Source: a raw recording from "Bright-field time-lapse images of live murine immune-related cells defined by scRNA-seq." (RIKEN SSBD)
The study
Single live mouse cells were filmed in bright field, then isolated by an automated cell picker and profiled by single-cell RNA sequencing, which gave each cell its type. One set covers three cell lines (T cell, leukemia, hematopoietic progenitor), apparently imaged as a mixture (inferred from the file name); the other covers primary blood CD4+ T, CD8+ T and B cells.

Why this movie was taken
It is one of many single-cell recordings that pair a cell's appearance over time with its sequencing-defined type; it was not chosen for any event. This cell was typed as T cell line. Greyscale transmitted light, Nikon Ti2-E inverted microscope, 20x objective, one focal plane; no fluorescent marker, and brightness is optical contrast that depends on focus. 30 frames, 1 min apart, 0 to 29 min. The field is a 32 x 32 µm crop, enlarged 4x from 100 x 100 px (0.08 µm per pixel as shown, so no real detail is added), with fixed contrast and no frames dropped or averaged. The crop appears re-centred on the cell in each frame, so travel cannot be read. No treatment, stimulus or control is recorded; medium, temperature and substrate are unknown.

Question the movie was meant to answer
What do this cell's outline, size, surface and internal texture look like over 29 min, and do they change?

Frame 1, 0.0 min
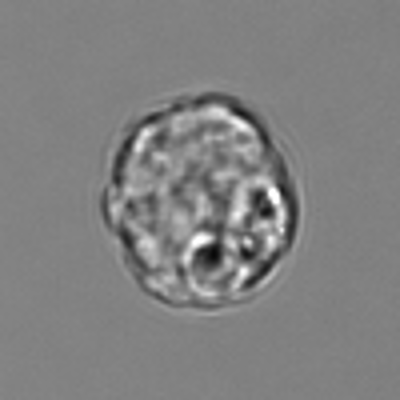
This mouse T cell line cell is a rounded, unpolarised cell, with no leading edge or trailing uropod. It measures roughly 15 by 17 µm, much larger than the 6–8 µm typical of a resting blood T cell (naive human T cells average about 209 µm³, or 7.4 µm across [PMC10225623]) and in keeping with a growing, cycling line. In lymphocytes generally, an actomyosin cortex under the membrane sets tension and shape, the nucleus fills most of the cell, and organelles crowd into the remaining cytoplasm. The cortex here holds a nearly smooth outline, broken by a shallow bulge on one flank and slight scalloping elsewhere, which could be small blebs or ruffles.

The broad, finely mottled region is probably nucleus with overlying cytoplasm, although no nuclear envelope can be traced. At the opposite end, the cell has gathered a round, sharply bounded body about 4 µm across and several smaller refractile ones. These are probably vacuoles, possibly endolysosomal; lipid droplets or engulfed material are alternatives, and bright-field contrast cannot separate them. Vacuoles could reflect active endocytosis or mild stress, but the intact margin gives no sign of lysis.

With no stimulus recorded, the movie follows unprompted behaviour: whether cortex, size and vesicles hold steady or remodel over 29 minutes.

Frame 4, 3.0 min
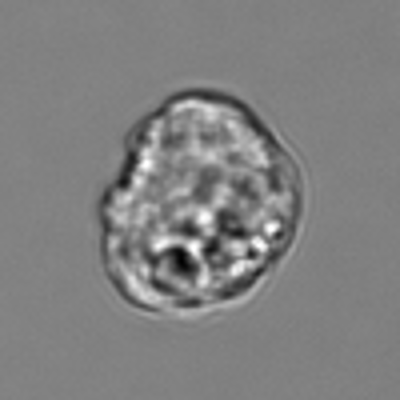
The cell is reshaping its cortex from minute to minute: it passes through a smooth oval at 1 min and an angular outline at 2 min to a pear shape, with one flank drawn inward next to a small surface bulge. Local actomyosin contraction probably pulls that flank in, while displaced cytoplasm rounds out weaker cortex elsewhere. Overall size remains near 16 by 18 µm, which favours redistribution of contents over marked swelling or shrinkage. Rolling of an already uneven cell could also change its silhouette.

The vacuole-like bodies stay crowded at the same end, so this organelle-rich region persists although its members rearrange. The large body loses its sharp boundary at 1 min and regains one by 3 min, slightly displaced. It most likely moved through the focal plane rather than fused or emptied, though one-minute sampling cannot prove it is the same body. No sustained leading edge or uropod has formed.

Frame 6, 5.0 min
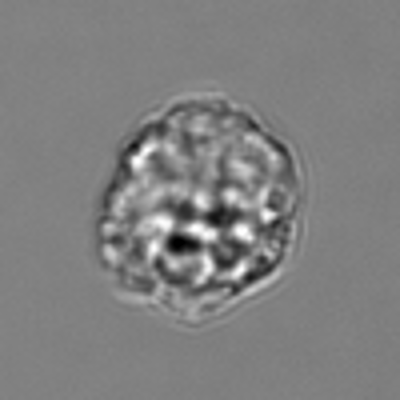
The cell's cortex contracts locally and then relaxes within about a minute. The flank that was drawn inward at 3 min becomes a sharp notch at 4 min, beside a lobe that juts out 2–3 µm. By 5 min the notch is gone and the cell is oval again. The lobe holds granules, so cytoplasm with organelles was displaced into it, unlike a fresh bleb, which is typically clear. Actomyosin tightening followed by release fits this best, though rotation could have turned the notch out of profile.

By 5 min the cell also shows a pale, nearly organelle-free fringe, up to about 2 µm wide and pointed, beside the vacuole-rich end. It is probably a bleb or thin ruffle; a focus shift, suggested by the coarser internal contrast, could also have revealed an existing edge. One frame does not establish polarity.

The large round body stays in nearly the same place throughout, strengthening the case that it is one persistent vacuole-like structure.

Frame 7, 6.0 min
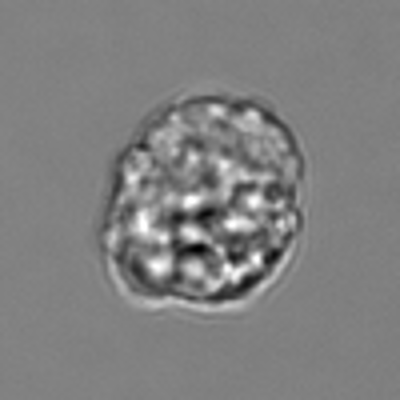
The cell has lost the pale fringe beside its vacuole-rich end within a minute, so the fringe was not the start of a stable leading edge. The margin there is now rounded, with organelle-filled cytoplasm reaching close to the edge and only a shallow dip between two broad lobes. In other cells, actin reassembles under a bleb's membrane and myosin pulls it back over roughly this time, so retraction of a bleb or small ruffle is plausible. A slight focus change or roll could also have hidden the fringe, since the internal contrast changed too.

Cortical unevenness has appeared elsewhere: one flank now has a small crease, and the opposite side a low bulge. The cell remains about 16 by 17 µm, with no sign of marked volume change.

The large vacuole-like body persists at the same end, still about 4 µm across. A second rounded profile now shows beside it, more likely brought into focus than newly formed.

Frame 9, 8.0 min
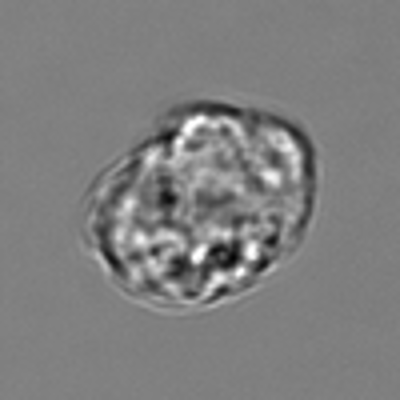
The cell has stretched from a compact, blunt-cornered form at 7 min into a slanted oval of about 19 by 15 µm at 8 min. Its projected area changes little, so it is probably redistributing cytoplasm rather than swelling. Its surface also smooths as the dip at the vacuole-rich end and the small flank crease disappear. Uneven cortical tension could squeeze the cell along one axis, although rolling an already oblong cell would look similar.

Organelles now sit back from the membrane along much of the margin, leaving a smooth, granule-poor rim. On the side away from the vacuoles, a scalloped arc separates this rim from the finely mottled interior. The arc could be the nuclear edge, or the boundary of granular cytoplasm beneath a broad bleb; a focus shift could also have exposed it.

The vacuole-rich region stays at the same end, but the 4 µm body fades at 7 min and cannot be identified at 8 min. It more likely left focus than emptied. The elongation is too new to call polarity.

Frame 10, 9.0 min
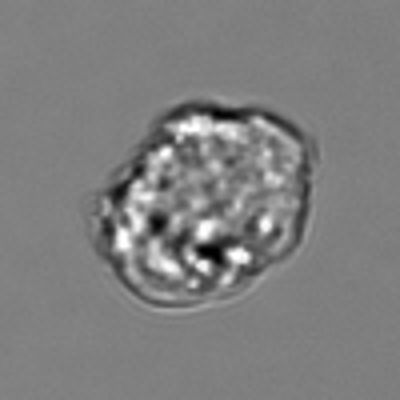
The cell has lost most of the smooth surface it had at 8 min. One flank flattens, a granule-bearing lobe about 2 µm across stands out at the end of that flank, and shallow dips return on the opposite side and at the far end. Renewed local cortical contraction that displaces cytoplasm into the lobe would explain this, as at 4 min, although rolling could bring existing bumps into profile. These are small surface changes on a form that is otherwise kept: projected size and the elongation, about 19 by 15 µm, are nearly the same as a minute earlier. Two minutes of elongation without a stable front still do not amount to polarity.

The scalloped arc has flattened into a patchy granular band, and mottled cytoplasm now fills its shoulders. A boundary this changeable fits cytoplasm refilling a shallow bleb better than a stable nuclear edge, but a focus shift could also erase it. A clear rim now lies outside the vacuole-rich end instead, so organelle-poor cortex is changing position. The refractile bodies remain clustered there, without a recognisable 4 µm body.

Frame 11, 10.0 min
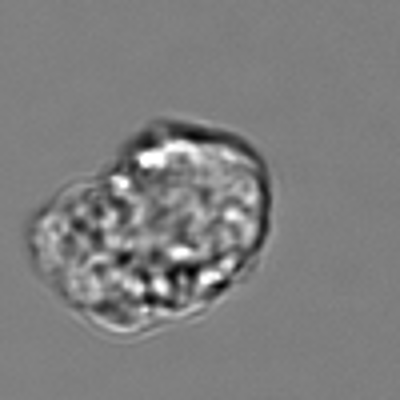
The cell pushes out its largest protrusion so far: a broad lobe about 5–6 µm long on the flank where a 2 µm granule-bearing lobe stood at 9 min. A notch marks one side of its base, and the cell is now about 20 µm long. Granular cytoplasm already fills the lobe, so cell contents have moved with the membrane. Contraction of the main body probably drove cytoplasm through a weaker patch of cortex, although actin-driven spreading could also contribute. The lobe's margin is fainter than the dark edge of the main body, as expected if it is thinner, though it may simply lie at another focal height.

The finely mottled, probably nuclear region stays in the main body, while refractile bodies line the adjoining flank. Projected area rises modestly, perhaps through flattening. Rolling explains a protrusion this large less easily than it did earlier bumps. This is the clearest front–rear asymmetry yet, but one frame cannot establish lasting polarity or direction of travel.

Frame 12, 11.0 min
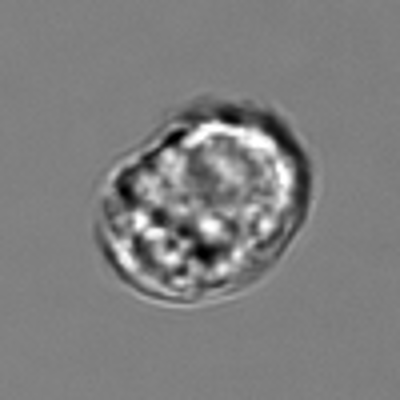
The cell has taken back its large lobe within a minute, returning to a compact oval of about 18 by 15 µm. The notch at the lobe's base has opened into a flattened flank, and granular cytoplasm is continuous across the place where the lobe joined the body. Cortical actomyosin probably reassembled and pulled the lobe in, but the cell body could instead have flowed forward into it; re-centring hides which end moved. Either way, the asymmetry at 10 min did not last as a protrusion. The drop in projected area fits a flattened lobe rounding up, without requiring volume loss.

Refractile bodies still crowd the half opposite the smoother, probably nuclear region, so this internal arrangement outlasts the shape change. A granule-poor crescent up to about 2 µm wide now lies beside them on one flank, possibly a new shallow bleb. The stronger bright and dark edges suggest a focus shift, which could also have exposed it.

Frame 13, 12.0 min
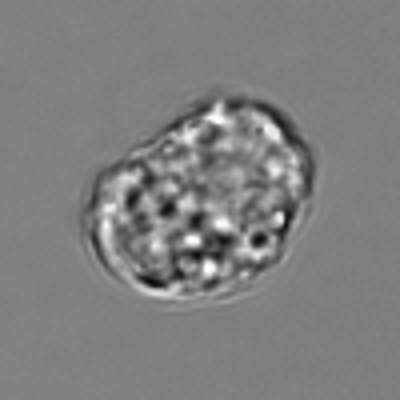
The cell lengthens slightly again, from about 18 to 19 µm, as the flank opposite the 11 min crescent straightens and takes on a shallow dip. At the end beside that flank, the margin has rounded out by about 1 µm into a granule-filled shoulder. Tension along the flank probably displaced cytoplasm there, but this is far smaller than the 10 min lobe, and projected area rises by only a few per cent.

Meanwhile the organelle-poor margin refills instead of extending. The clear crescent seen at 11 min beside the refractile bodies now contains granular cytoplasm, and the surface there is also slightly flattened. This fits a small bleb being reabsorbed as its cortex reassembles, although the softer edges show that focus shifted again, which could also reveal granules there.

Several compact bodies about 1–1.5 µm across stand out, one ringed by lighter contrast where the crescent was. They are probably vesicles or granules brought into focus, not newly made. Mottling now covers more of the presumed nuclear region, probably cytoplasm above or below it, so its boundary remains unresolved.

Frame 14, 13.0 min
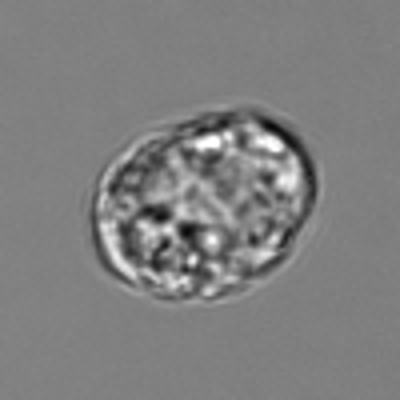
The cell has relaxed into a nearly even oval of about 18 by 15 µm, undoing the unevenness of the previous minute. The flank that was flattened and dipped at 12 min now bows outward by roughly 1 µm, while the granule-filled shoulder beside it has sunk back. These paired, opposite changes at similar overall size suggest that cortical tension eased along the flank and cytoplasm flowed back under it, though a small roll could give the same silhouette. A thin double contour along the refilled flank may be membrane slightly ahead of granular cytoplasm, or just an edge out of focus.

Inside, the compact body with the light ring has lost that ring and much of its contrast, more likely by leaving focus than by dissolving. Other refractile bodies have shifted but stay clustered in the same half. Pale streaks now cross the smoother central region; they could be nuclear folds or overlying cytoplasm, and bright field cannot decide.

Deformation followed by rounding again leaves no lasting polarity.

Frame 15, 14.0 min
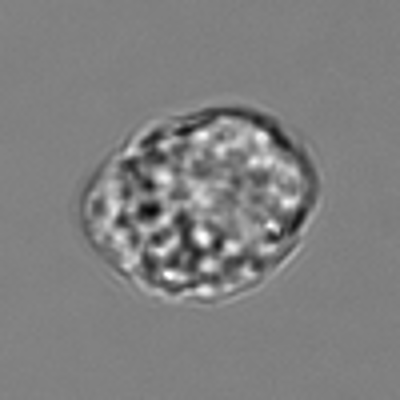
The cell is bulging again from the organelle-rich end, where a broad, low lobe pushes the margin out by roughly 1 µm and lengthens the cell to nearly 19 µm. The flanks on either side of it straighten, with slight dips where they meet the main body. Mild cortical tension there could squeeze cytoplasm toward a weaker end, repeating the 10 min protrusion on a smaller scale. The lobe already holds some granules but is paler and fainter-edged than the body, so it is probably thinner; a roll or focus shift could exaggerate it.

The organelle-rich end and the long axis have both swung round by roughly 80° since 0 min, so the cell has probably turned slowly as a whole while its surface was reshaping. A cell free enough to turn is unlikely to be firmly attached, which keeps rolling in play for the smaller silhouette changes.

Refractile bodies now appear as many separate spots of 1–1.5 µm, most densely beside the lobe and along the adjoining flank, with a few lining the far margin. They leave a smoother, mottled area off-centre toward the opposite end, which fits organelles packed around a large nucleus. The pale streaks seen at 13 min have broken up, so they were probably overlying cytoplasm or focus-dependent texture.

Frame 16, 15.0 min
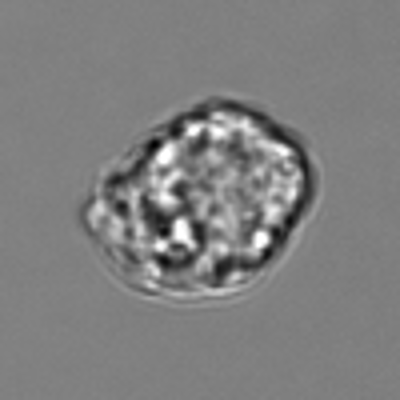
The cell keeps the lobe at its organelle-rich end for a second minute but makes it more lopsided. One adjoining flank has drawn in by roughly 1 µm, turning the slight dip at 14 min into a distinct step, while the lobe's tip stays about as far out and overall length remains near 19 µm. Local actomyosin tightening at the lobe's base would do this, although a small roll could also bring the step into profile. A faint sliver of membrane or thin cytoplasm lies outside the indented dark edge, so part of the inward shift may be granular contents pulling back from the surface.

On the opposite flank, a granule-poor rim up to about 2 µm wide now runs from the lobe along the margin, possibly another shallow bleb. Stronger internal contrast points to a focus shift, which could also have exposed it and made the refractile bodies look fewer and larger, so fusion need not be invoked. These bodies still border the finely mottled, probably nuclear region.

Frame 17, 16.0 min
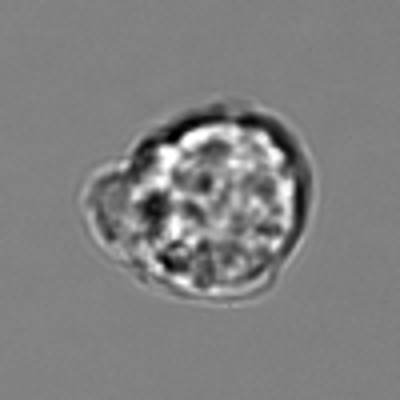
The cell turns its lopsided lobe into a rounded, sharply necked one that looks like a true bleb. It protrudes nearly 4 µm from the organelle-rich end, with a deep notch on the side where the step stood at 15 min. Its tip is hardly further out, so the change is mostly in shape: the lobe rounds into the stepped side while the opposite flank draws in slightly, and the main body becomes rounder. Tightening around the base, with fluid cytoplasm pressed into weakly supported membrane, would produce this.

Unlike the granule-filled lobe at 10 min, this one is mostly smooth and pale, with refractile bodies held back near its neck. In other cells, fresh blebs look clear because membrane parts from cortex before organelles follow. The faint sliver outside the dark edge at 15 min may have been an early sign of this, although the present focus shift could also hide granules.

A ringed body about 2 µm across stays near the neck, and a thin clear rim appears at another margin, perhaps a second shallow bleb.

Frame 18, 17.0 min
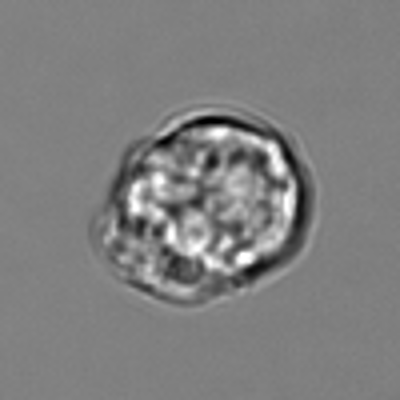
The cell has taken back its smooth bleb within a minute, leaving only a pale bump of about 1 µm on that side. The notch at the bleb's neck has filled out, and granular cytoplasm now occupies a broad, low shoulder between the old bleb site and the adjoining flank. Cortex probably reassembled under the bleb's membrane and pulled it in while the neck relaxed. The shoulder's faint edge suggests it is thinner than the main body, although a roll could carry the bleb partly out of profile.

The thin clear rim at the other margin has also gone, and the cell surface dips slightly there, consistent with a second shallow bleb being resorbed. A narrow granule-poor rim persists beside the old notch.

Inside, a dark round body nearly 3 µm across lies near where the ringed body was and may be the same one. A paler ringed profile beside it probably came into focus. Neither shows that a new vacuole formed.

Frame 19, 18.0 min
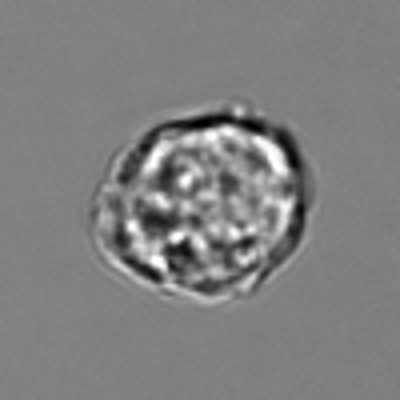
The cell is rounding up again: the low shoulder left after the bleb has merged into the main contour, and the step beside the granule-poor rim has filled out, leaving a compact form of about 17 by 15–16 µm. The shoulder's faint margin is now a strong dark edge like the rest of the body, so that region has probably thickened as cytoplasm evened out under a more uniform cortex, although a focus shift would also strengthen the edge.

Small surface activity continues. The cell's pale 1 µm bump has broadened into a shallow, granule-poor rim, a tiny bump has appeared on one flank, and a pointed sliver stands at the far side of the former shoulder. These could be minor blebs, ruffles or membrane folds left as the surface drew in.

The ringed body is no longer recognisable, and the dark body beside it is now an irregular patch. Because texture changed throughout the cell, defocus or rolling is likelier than fusion or emptying.

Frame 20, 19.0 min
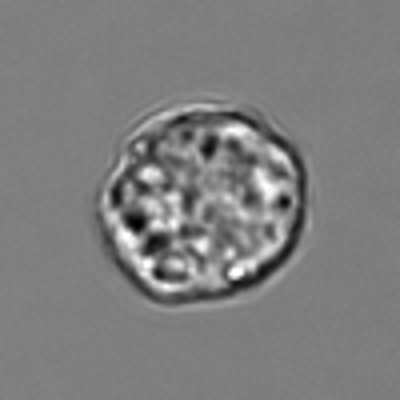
The cell settles further into a rounded state: it is now about 16–17 µm across in both directions, with a nearly continuous margin. The pale rim on one flank, the tiny bump and the pointed sliver have all gone within a minute. This favours minor blebs or folds being drawn back under a more evenly tensioned cortex, although a focus shift could also hide thin membrane. Size remains similar, so rounding needs no volume change. The surface is not quite still: a blunt corner bulges slightly beside the organelle-rich region, and a narrow clear rim with a small dent at one end lies along another flank.

A ringed body nearly 3 µm across is distinct again, close to where the irregular dark patch lay at 18 min. It may be the vacuole-like body returning to focus, which would weaken any case for emptying. Compact dark bodies about 1–1.5 µm across now stand out nearby and at the opposite margin, probably also through focus or rolling, around a finely mottled, presumably nuclear centre.

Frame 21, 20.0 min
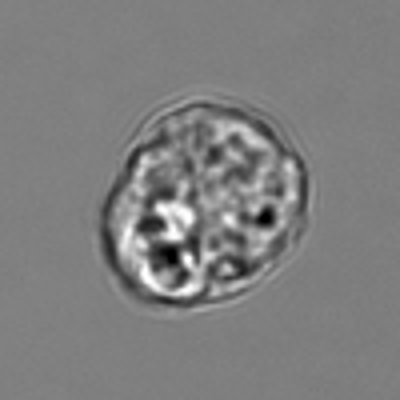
The cell stays compact, but the even rounding seen at 19 min does not last: it is now about 17 by 15 µm. Its cortex becomes angular again, with one flank flattened around a shallow dent and a small step near the opposite margin. The narrow clear rim on the now-dented flank is gone, while a granule-poor band 1–2 µm wide lies beside the organelle-rich region and a thinner, faint-edged one on another side. Small patches of cortex are probably tightening and releasing again, although a roll or focus shift could also move these rims.

Refractile organelles now look more tightly grouped, separated from the mottled, probably nuclear region by a dark seam. The seam could be the nuclear edge, a nuclear fold or overlying cytoplasm; without matching inward pinches at the surface, it is not evidence of division. The ringed body has become a dark patch with a paler end, and a second ringed profile appears across the seam, both more likely through focus than vacuole formation.

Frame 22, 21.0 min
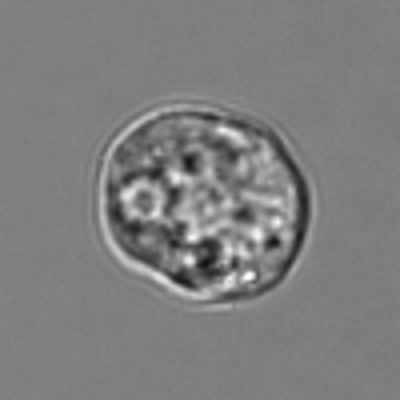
The cell redraws its outline more between 20 and 21 min than in any earlier minute, without changing overall size. The flank dented at 20 min bows out into a smooth curve, while the rounded margin beside the organelle-rich region flattens into a slightly concave stretch about 5 µm long. The long axis swings by about 90°, yet the cell still measures 17–18 by 15 µm. Tension easing in one patch of cortex and rising in the next would do this, with cytoplasm pushed between them, although a roll could swap these profiles too.

A roll gains weight because the interior changes throughout. The tight organelle group is no longer recognisable, and refractile bodies now spread along the lower margin and one adjoining side. The dark seam has vanished, so it was probably overlying cytoplasm or a focus-dependent edge, not a stable nuclear boundary. A ringed body about 3–3.5 µm across, vacuole-like, now sits beside the flank that filled out. It may be the earlier one carried into focus, but its identity cannot be traced. The pale margin on that side, opposite a dark one, also indicates changed focus or tilt.

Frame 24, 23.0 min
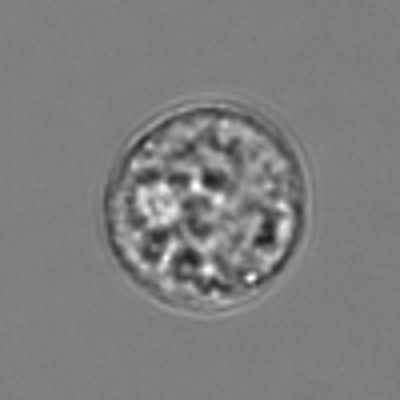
The cell's cortex evens out over these two minutes, bringing it to the roundest form so far, about 16–17 µm in both directions. At 22 min the concave stretch has already filled out, with a granule-poor rim extending along that side, while the adjoining flank is flattened. By 23 min that flank has rounded too, granules sit closer to the margin and no notch or lobe remains. Local contraction probably relaxed, letting cytoplasm push the membrane out before organelles followed. Size is nearly unchanged, so swelling is not needed.

Rolling explains this less well than at 21 min: a bright refractile spot near the margin and a dark body along the neighbouring side hold almost the same positions. The ringed, vacuole-like body also stays on its flank, shifting by only 1–2 µm; it sharpens at 22 min, then becomes a mottled pale patch, probably through defocus. Two other ringed profiles seen at 22 min are no longer distinct, which need not mean fusion. Earlier rounding was brief, so quiescence is unproven.

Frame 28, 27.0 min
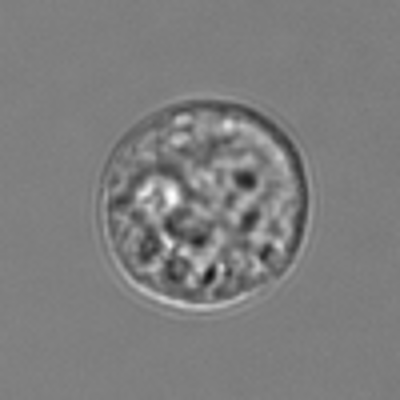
The cell stays rounded through this interval, its longest quiet spell so far. It holds about 16–17 µm in both directions, without a lobe, bleb or deep notch, and successive outlines overlap by 93–95%, against about 90% on average up to 22 min. Its cortex is quieter but not still: a blunt corner and flattened flank at 24 min round out as an adjoining stretch flattens at 25 min. That stretch has bowed out by 26 min, and only a slight flattening with a tiny notch remains elsewhere at 27 min. Cortical tension is probably more even now, with weak local contractions still passing. Internal contrast is lower than at 9–20 min, so a changed focal height may also hide thin membrane. Rounding alone is not evidence of mitosis, and no chromosome plate or furrow is visible.

The vacuole-like body, about 3–3.5 µm across, keeps its place on one flank throughout, with its ring sharpest at 26 min. This supports one persistent structure that had merely defocused at 23 min, and argues against a large roll. The bright refractile spot drifts roughly 1 µm inward by 26 min, then is lost, probably from focus. Other dark bodies shift within the organelle-rich half, leaving the smoother, presumably nuclear region opposite.

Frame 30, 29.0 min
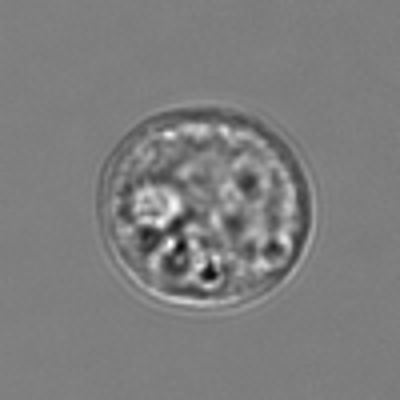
The cell ends the movie rounded, with only slight cortical remodelling. The flank with the tiny notch flattens at 28 min and bows out again by 29 min, leaving an oval of about 17 by 16 µm. A granule-poor rim, first a thin double contour on the opposite flank, is 1–1.5 µm wide there by 29 min and extends along the neighbouring margin. Membrane may have eased outward ahead of organelles, or granules drawn inward, though a focus shift could also expose this rim.

The vacuole-like body shifts less than 1 µm, while dark and ringed bodies beside it look sharper and more tightly grouped. In the smoother region, one compact dark spot holds its place; it could be a nucleolus rather than a cytoplasmic granule, but no nuclear envelope confirms this.

Over 29 minutes, the cell repeatedly deformed and recovered at broadly similar size, most strongly at 10 and 16 min. It showed no lasting polarity, division or lysis; whether the late calm would persist is unknown.

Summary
This T cell line cell probably balances actomyosin tension in its cortex against the pressure of its cytoplasm. Where cortex tightens, the flank draws in; where it is weak, the surface bulges, then recovers as cortex reassembles. This mechanism is inferred, since no molecule was labelled. The cell began as an uneven oval at 0 min and showed notches, bumps and transient fringes through 9 min. At 10 min it extended a granule-filled lobe 5–6 µm long, lost by 11 min. A second lobe rose at 14 min, became a smooth, necked, bleb-like protrusion at 16 min and was largely gone by 17 min, beside a low granular shoulder. Its long axis and organelle-rich end turned together by roughly 80° over the first 14 min, so the cell probably also turned slowly as a whole. The cell rounded by 19 min, turned angular at 20–21 min, when its outline changed most within a single minute, then stayed mostly rounded from 23 to 29 min with weak remodelling. Vacuole-like and refractile bodies mostly crowded one half, leaving a smoother, probably nuclear region opposite. No lasting polarity, division or lysis appeared.

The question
The movie answers this partly. Outline and surface clearly change: an uneven oval at 0 min, a lobed, flattened form at 9 min, a low end-lobe at 14 min, near-round at 19 min and smooth at 29 min, with the strongest departures from a rounded form at 10 and 16 min. The long axis is about 1.4 times the short one at 10 min and about 1.1 times from 22 min on. Size is broadly steady, about 15 by 17 µm at first and 17 by 16 µm at the end, with projected area within about 6% of its mean, although one focal plane cannot give volume. In zebrafish germ cells, too, blebs fill by redistribution at constant cell volume [PMC6391022]. Internal texture is granular with ringed bodies and a finely mottled region, but its changes mix real movement with focus shifts and rolling. One cell cannot show what is typical of this line, and re-centring hides migration.

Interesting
1. The two large protrusions differed: cytoplasmic granules filled the 10 min lobe but were mostly absent from the 16 min one. This could mean contraction-driven flow versus membrane detachment, or two stages of one process. Confidence is moderate for the difference, low for the cause. Imaging F-actin and membrane every few seconds, with and without a myosin inhibitor, would test it. Reducing Arp2/3 is a less clean test, because Arp3 knockdown itself causes blebbing in primary T cells [PMC7028084].

2. The cell became calmer after about 23 min. Successive outlines overlapped by about 94%, against 90% earlier. Three other cells of this line, one from the same plate, kept reshaping at a steady rate to the end (91–93%), so the calm is not a response shared by the line at this time. The cell may have adapted to handling, changed metabolically or merely paused, and a focus change at about the same time could hide thin blebs. Confidence is moderate for the calm, low for any cause. Longer recordings of many cells, with known temperature and a viability dye, could separate these.

3. The cell keeps vacuole-like bodies 3–4 µm across, including one on the same flank from 21 to 29 min; continuity with the 0 min body is unproven. They could be endolysosomes, lipid droplets or stress vacuoles. Confidence is moderate that such bodies persist, low on identity. LysoTracker, a neutral-lipid dye and dextran uptake with z-stacks would distinguish them.

